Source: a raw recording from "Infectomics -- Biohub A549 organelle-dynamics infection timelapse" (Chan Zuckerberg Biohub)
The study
The archive films live A549 human lung adenocarcinoma cells carrying fluorescent reporters, with and without flavivirus infection, to follow organelles over time on Mantis, a combined label-free and light-sheet microscope. With this marker there are 45 Zika fields (MOI 5, five wells) and 9 uninfected fields (one well).

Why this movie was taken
It is one field of that collection, not chosen for what it shows, and may be uneventful. Zika virus, MOI 5. Left: light-sheet fluorescence, green = SEC61B (endoplasmic reticulum), magenta = pAL17 (viral infection reporter). From general knowledge, not the record, such sensors are anchored in the endoplasmic reticulum and move into the nucleus once cut by the viral protease. Right: label-free phase of the same field, one plane. 57 frames, 30 min apart, 5 to 33 h after infection (taking the archive's 'hours post perturbation' as the first frame); 0.260 µm per pixel. Nine frames are empty and shown black. Fluorescence is a projection that may not span the cells' depth, at gamma 0.7 and fixed contrast; the brightest parts can saturate. No bleaching, drift or focus correction. Fields of one well can overlap.

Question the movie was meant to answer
Do the distribution of the ER marker, the infection reporter and the cells' shape change over time after Zika virus is added, and if so when and in which cells?

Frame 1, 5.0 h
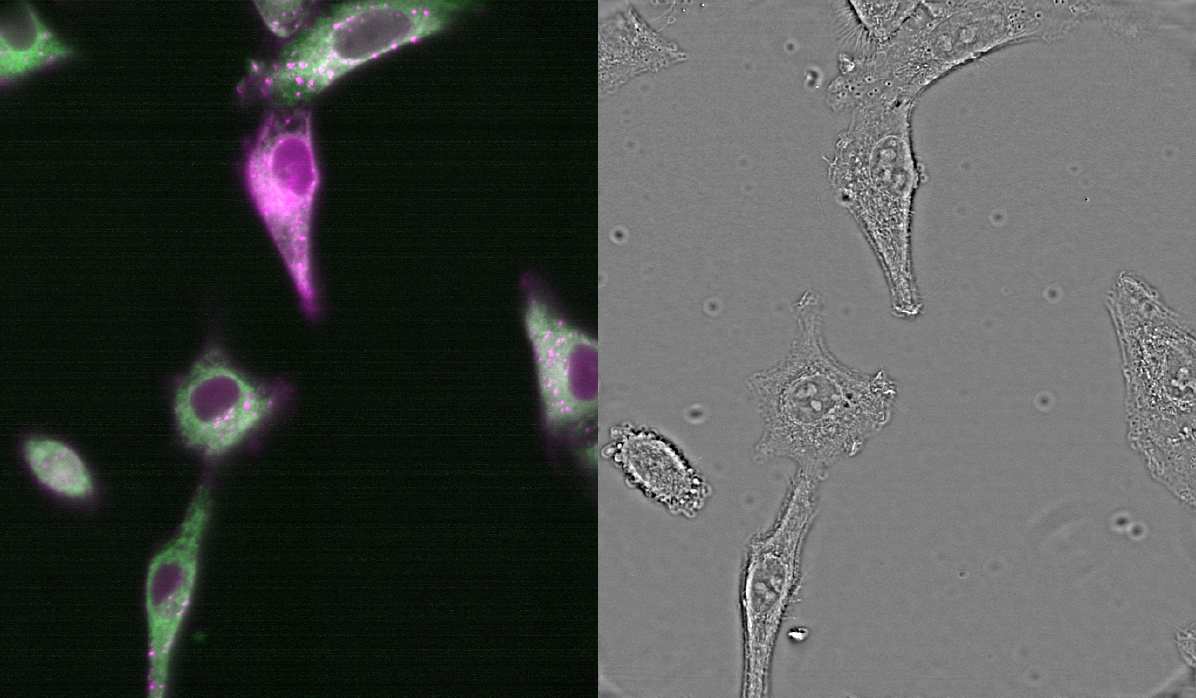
These are A549 lung epithelial cells, sparse enough that most have free edges. SEC61B is part of the translocon, the channel that threads new proteins into the endoplasmic reticulum, so it marks that network and the nuclear envelope joined to it. Zika virus depends on the same membrane: in other work its polyprotein is made and cut there, and the ER is remodelled into replication compartments around the nucleus. pAL17 probably reports the viral protease by moving from ER to nucleus, so the movie asks when each cell shows that shift, and whether ER and shape change with it.

At 5 h most cells look healthy, well spread or spindle-shaped, with clear nucleoli in phase and an ER that fills the perinuclear cytoplasm without an obvious condensed mass. pAL17 expression varies: one tapered cell is far brighter than its neighbours, yet its nucleus remains dimmer than its cytoplasm. Several others hold pAL17 in cytoplasmic puncta, perhaps lysosomes or aggregates, plus a diffuse nuclear signal. That nuclear pool could be baseline leakage or early cleavage; only a later rise within the same cell would favour infection. One small, compact cell has a knobbly, blebbed margin, so it may be poorly attached, stressed or near division.

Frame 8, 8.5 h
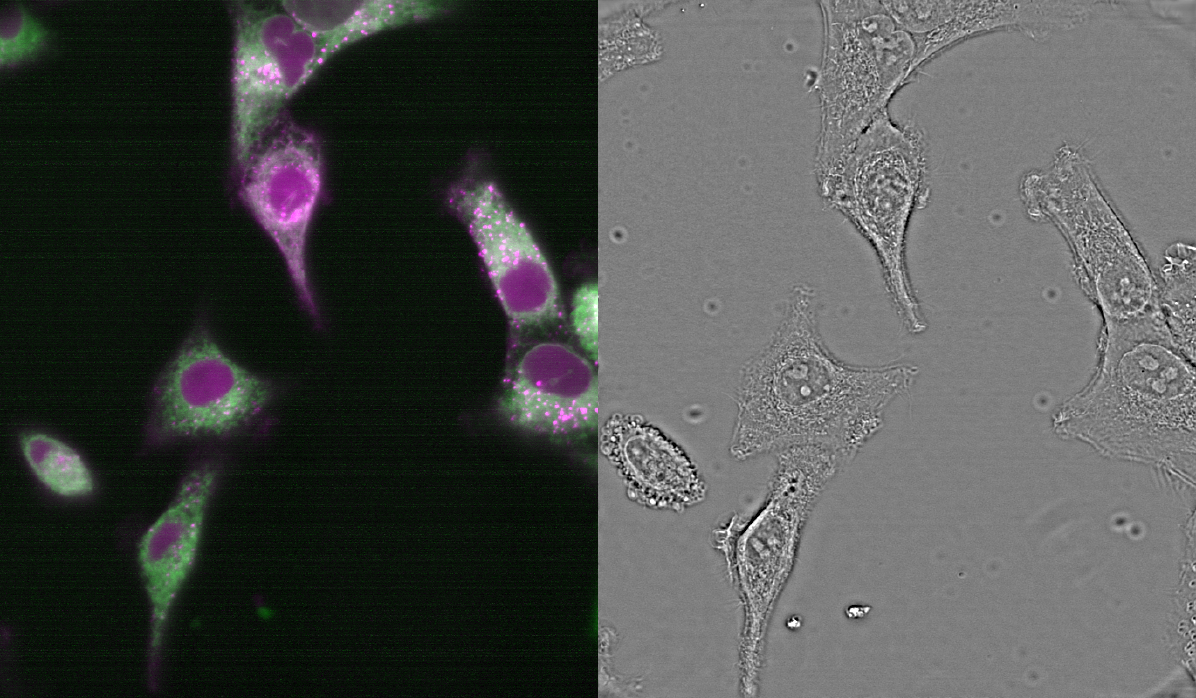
PAL17 begins to shift from cytoplasm toward nucleus, as expected if viral protease is starting to cut the sensor. It is clearest in the star-shaped cell: from 6 to 8.5 h its nucleus brightens by about half while the cytoplasm around it dims by a quarter, and the nucleus overtakes that cytoplasm at about 7 h. Bleaching cannot produce a nuclear gain, and in uninfected fields nuclei stay at roughly 0.6 of their cytoplasm at this time, so early cleavage is the likely reading. In the bright tapered cell the nucleus barely changes while the cell body dims by about a third; by 8.5 h the nucleus outshines most of the body but not the perinuclear ER, so sensor turnover or bleaching could explain that cell. A distinct nuclear signal also emerges in the small compact cell.

SEC61B still fills the cytoplasm as a spread network, with no lasting perinuclear mass, so the ER shows no obvious remodelling yet. The cells stay motile: one on the right shortens, then elongates and crawls inward behind a ruffling front, its puncta retained, while neighbours follow. The compact cell remains blebbed without dividing, which makes imminent mitosis less likely.

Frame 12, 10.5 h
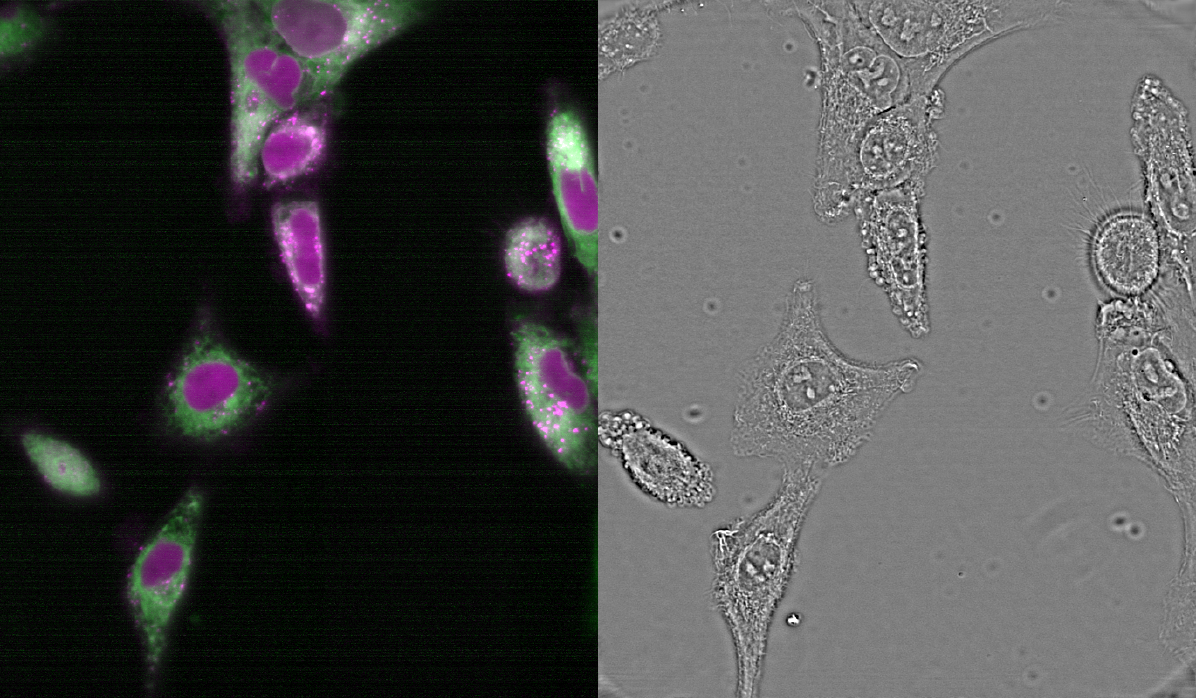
Two cells enter mitosis, so division now explains part of the pAL17 redistribution. The bright tapered cell divides between 8.5 and 9.5 h: two rounded daughters appear with pAL17 spread through both and no clear nuclei. By 10 h they are spreading, and pAL17 is concentrated in their re-formed nuclei. Such quick recovery probably reflects re-import of a soluble, nuclear-targeted pool, which could be cleaved sensor or baseline leakage.

On the right, the puncta-rich cell shows the opening phase. At 10 h its nucleus loses much of its pAL17 while SEC61B-marked folds remain, suggesting the envelope becomes leaky before it disassembles. At 10.5 h it has rounded up on retraction fibres, with a central band in phase consistent with a metaphase plate. These cells can still cycle, which does not exclude infection.

Division is not the whole story. Without dividing, the star-shaped cell's nucleus keeps gaining pAL17, to about twice its surrounding cytoplasm, and the spindle cell's nucleus follows; nuclei in uninfected fields do not cross that balance at 10.5 h, so cleavage probably feeds the nuclear pool. The nuclear signal in the compact blebbed cell has faded for now. SEC61B shows no new perinuclear mass in the star-shaped or spindle cell.

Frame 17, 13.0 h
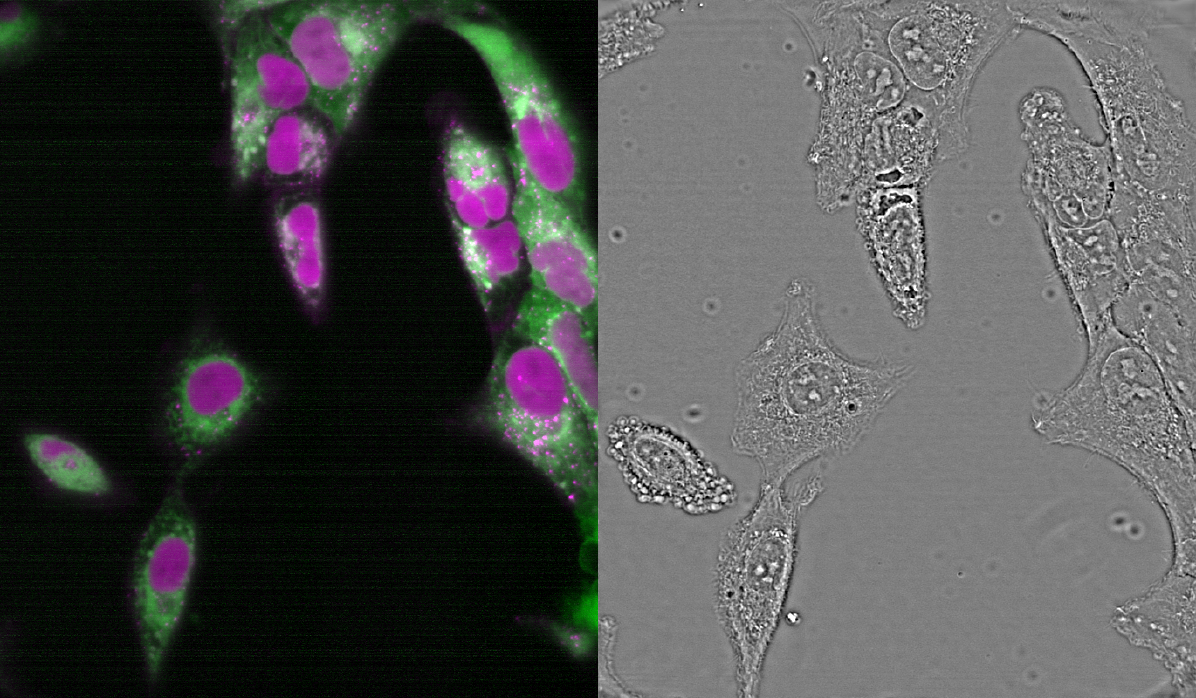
PAL17 now moves into most nuclei, and this marks infection. By 13 h nearly every measurable nucleus outshines its own cytoplasm, often about twofold, whereas at 5 to 7 h none did. In the star-shaped cell the nucleus holds steady while the cytoplasm loses over a third of its signal. Uninfected fields at 13 h keep nuclei at roughly half to two-thirds of their cytoplasm, so viral protease cleavage is the best explanation, in incoming neighbours as well.

The cell in metaphase at 10.5 h completes division within about 30 min: by 11 h two daughters are spreading, with pAL17 already concentrated in their re-formed nuclei. This repeats the first division and supports fast re-import of a soluble, nuclear-targeted pool. The upper daughter's nucleus becomes multilobed by 11.5 h and stays so to 13 h, perhaps because the envelope re-formed around unevenly gathered chromosomes; uninfected A549 cells also show lobed nuclei, so an effect of Zika cannot be inferred. Both daughters pack SEC61B to one side of the nucleus, perhaps a leftover of division and their narrow shape.

The tall right-hand cell has a dense SEC61B patch beside its nucleus at 10.5 to 11.5 h, but this thins as the cell elongates, favouring cell thickness over a stable viral compartment.

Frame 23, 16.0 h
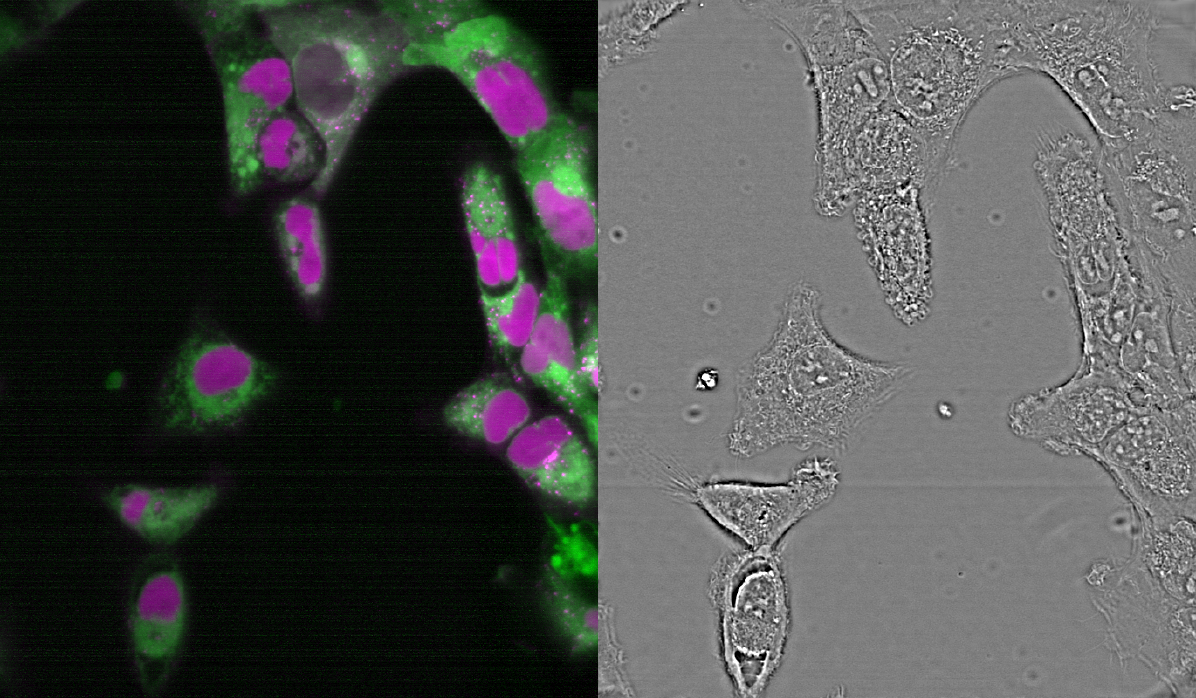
A third cell divides, the puncta-rich one at the lower right. By 15 h its nucleus has emptied of pAL17, leaving SEC61B-marked folds; at 15.5 h it is two rounded daughters, and by 16 h pAL17 is back in both nuclei. This again shows that the nuclear pool is soluble and quickly re-imported.

The large nucleus in the upper group may be starting the same sequence. Between 15 and 16 h it loses more than half of its pAL17 while the surrounding cytoplasm gains it, yet its outline and nucleoli stay intact. Leakage before mitosis is possible, as is failing import or an envelope rupture; rounding next would favour mitosis.

The first local ER condensations appear. By 15.5 to 16 h a dense SEC61B patch sits against the nucleus of a right-hand cell, and another lies beside the large upper nucleus, while uninfected cells keep an evenly spread ER. The star-shaped and spindle cells still lack such a patch, so the change is not shared by all cells.

The compact cell regains pAL17 at one end from 13.5 h, where its nucleus now lies. It sheds its blebs by 15 h, then spreads and crawls to the spindle cell, so its stressed look was reversible. The spindle cell shortens, and bright clefts appear around its nuclear region, perhaps vacuoles or one cell enfolding another.

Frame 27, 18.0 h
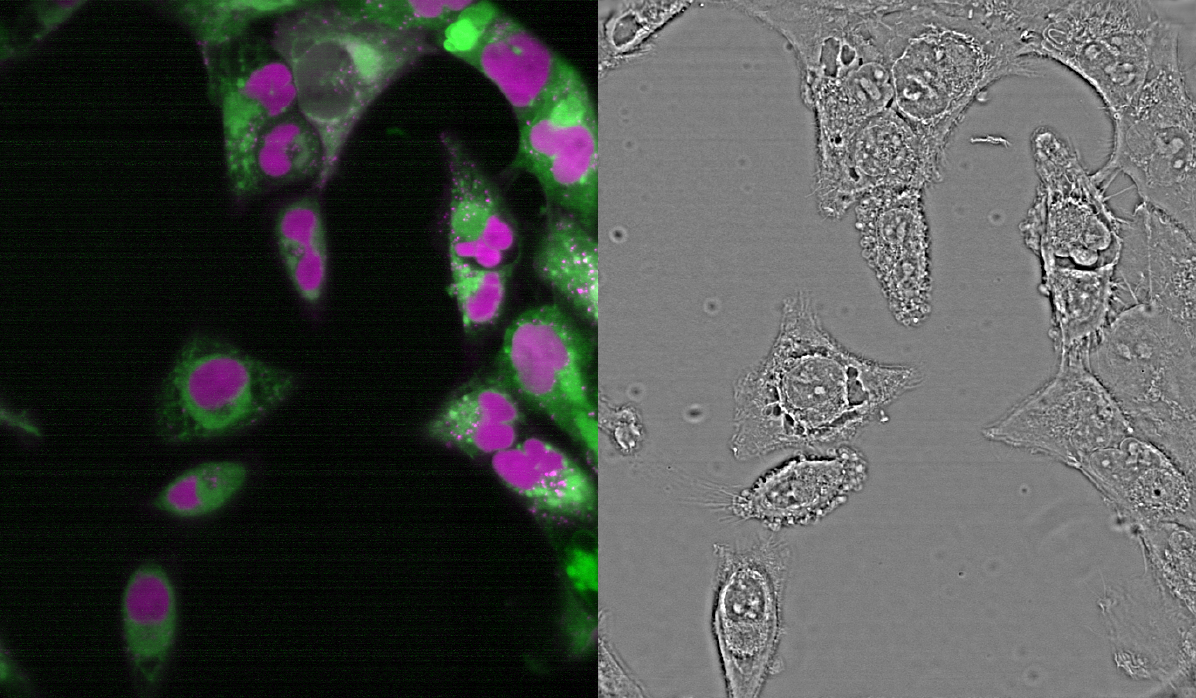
Several cells now show stress-like remodelling, which fits advancing infection but is not specific to it. The large nucleus in the upper group stays depleted of pAL17 through 18 h, with its outline intact and no rounding. The dividing cells rounded within about 30 min of emptying, so this weakens my mitosis idea and favours failed import or a leaky envelope. SEC61B remains dense beside this nucleus.

The star-shaped cell is no longer steady: phase-bright clefts open around its nucleus by 17 h and enlarge, while SEC61B closely rims the nucleus. Zika can cause ER-derived vacuolation in other work, but these could be non-ER spaces or retraction. The spindle cell's similar clefts largely close, so they can be reversible.

In the upper right cell, the nucleus becomes indented beside a SEC61B patch that persists through all frames, probably a viral compartment pressing on it: in another Zika study such ER compartments rise steeply from 16 h (PMC10754076). The right-hand daughter pair retracts on fibres by 18 h as its upper nucleus becomes more lobed; the compact cell shortens and blebs again.

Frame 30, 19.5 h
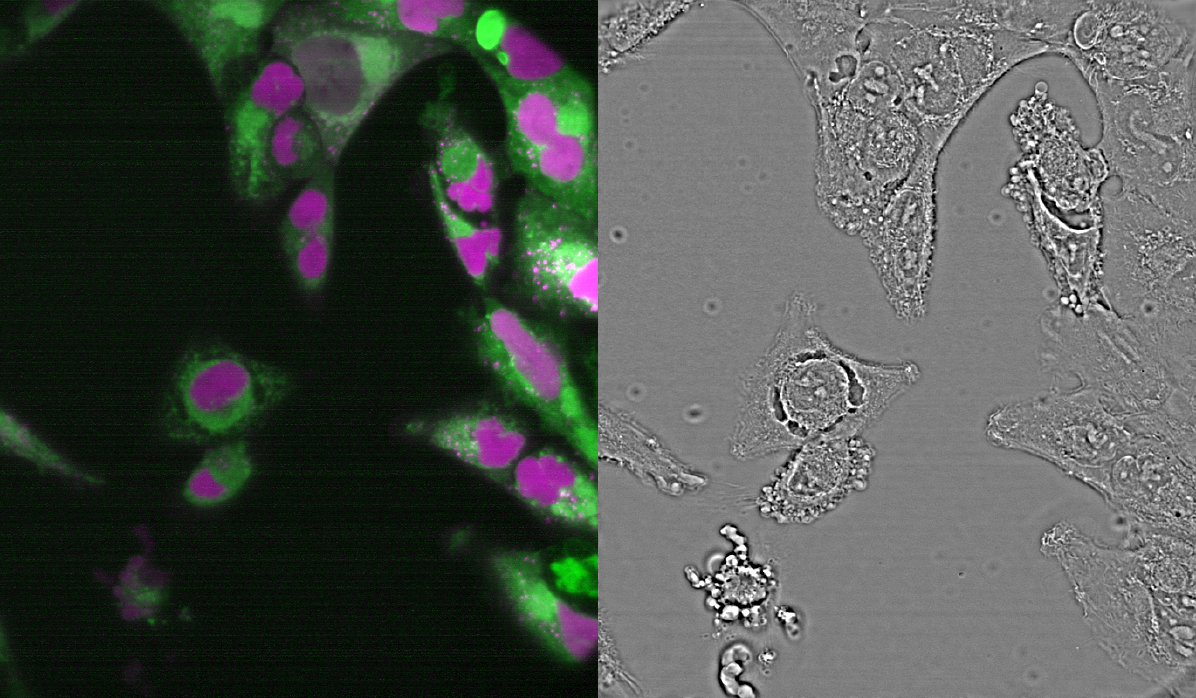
One cell dies here: the isolated spindle-shaped cell at the lower edge. At 18 h it has an ordinary outline and a pAL17-rich nucleus; by 18.5 h it has shrunk around a compact pAL17 spot and blebs vigorously, and by 19.5 h it is in fragments, with weak pAL17 spread through them and little SEC61B. Condensation followed by fragmentation resembles apoptosis. Infection is a plausible trigger, but neighbours with equally nuclear pAL17 survive.

The blebbed cell beneath the star-shaped cell smooths, then blebs again, so blebbing alone does not predict death. The star-shaped cell's perinuclear clefts persist without collapse.

The right-hand daughter pair contracts, then re-extends while its nuclei change shape, suggesting cytoskeletal forces on soft nuclei. A rounded SEC61B mass beside the upper daughter's nucleus survives these changes, which weakens my "leftover of division" explanation. Similar masses adjoin the notched nucleus at upper right and the pAL17-depleted one, favouring local ER remodelling, perhaps viral.

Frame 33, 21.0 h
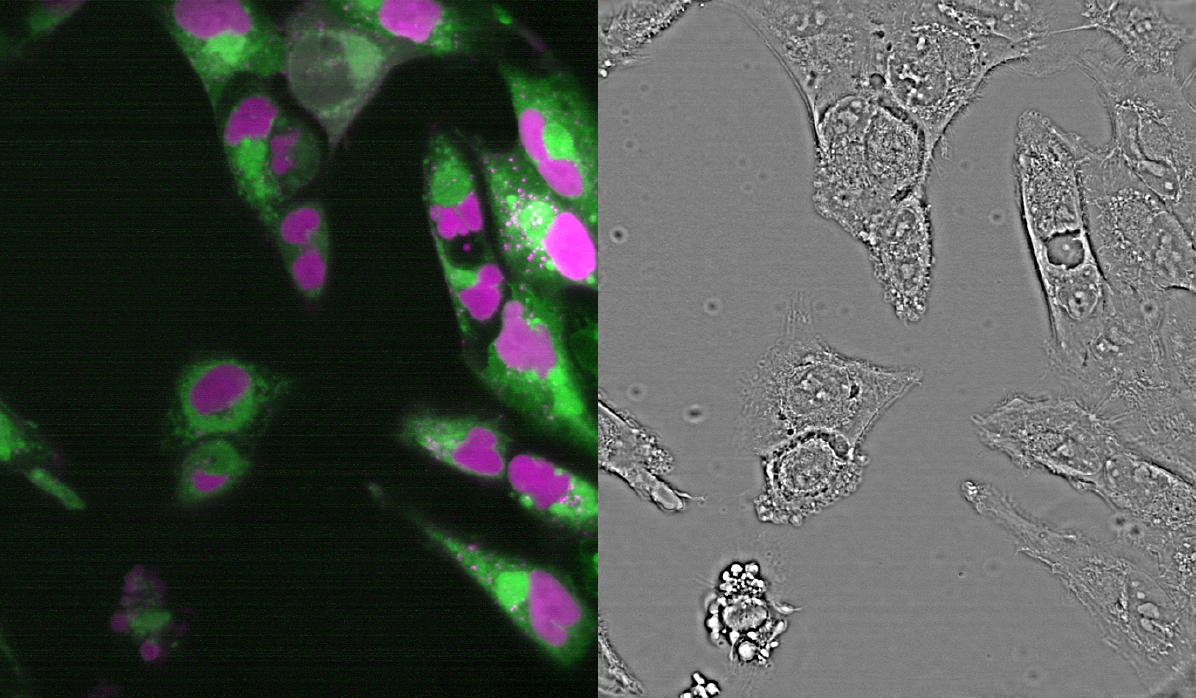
Rounded SEC61B masses now look like a recurring local ER remodelling. They persist beside the upper daughter's lobed nucleus and in the notch of the upper right nucleus, even as the cells change shape. The lower right cell develops a similarly compact mass against its nucleus while extending a long process. A Zika replication compartment pressing on the nucleus is plausible, but SEC61B cannot identify viral membranes.

The right-hand daughter pair loses most of its blebs by 20.5 h and elongates. A rounded space excluding most of both markers now separates its nuclei, probably a large vacuole or a pocket between apposed cells.

The star-shaped cell's perinuclear clefts shrink while similar ones open in the cell beneath, so they are reversible and do not by themselves signal imminent death. That lower cell's pAL17-positive nuclear area also contracts into a small crescent, suggesting nuclear deformation or stress. The depleted upper nucleus neither refills nor loses more pAL17, staying near the level of its cytoplasm, and it does not round; this steady equality fits a leaky envelope or failed import better than mitosis.

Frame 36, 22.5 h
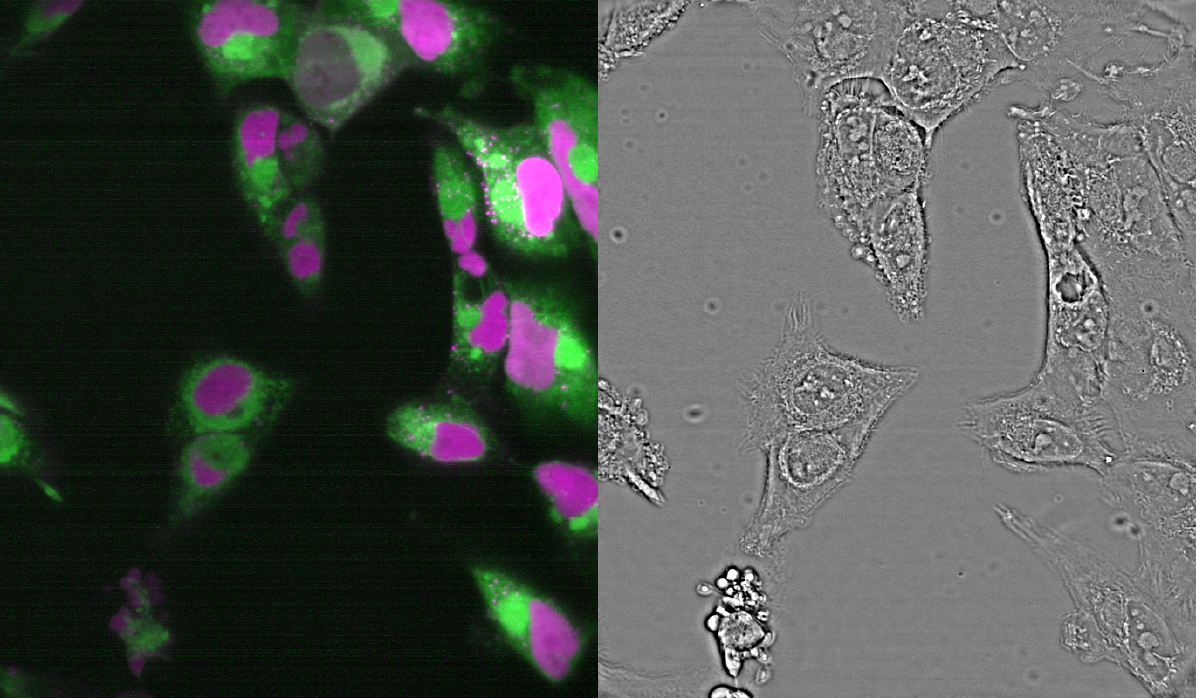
Localised ER remodelling becomes more convincing, because one compact SEC61B mass now forms within this interval. In the large cell beside the right-hand daughter pair, a diffuse streak gathers by 22 h and is a rounded body in a notch of the nucleus by 22.5 h. Similar masses persist in its neighbours, while the ER in uninfected fields remains evenly spread. A viral replication compartment is therefore likely. ER crowded around the centrosome is not a rival idea: in Zika-infected astrocytoma cells the compact compartment forms close to the centrosome, beside a bean-shaped nucleus (PMC8699624).

The daughter pair's rounded space shrinks and is crossed by SEC61B-positive strands by 22 h, so it is dynamic. At 22.5 h a pAL17-filled body appears separate from the upper lobed nucleus, probably a lobe pinched off or joined by an unseen bridge.

The cell beneath the star-shaped one closes its clefts and spreads, again showing recovery. Its pAL17 crescent hugs a SEC61B mass, and the oval in phase appears to contain both; I would now read the crescent as a nucleus displaced by ER rather than simple stress.

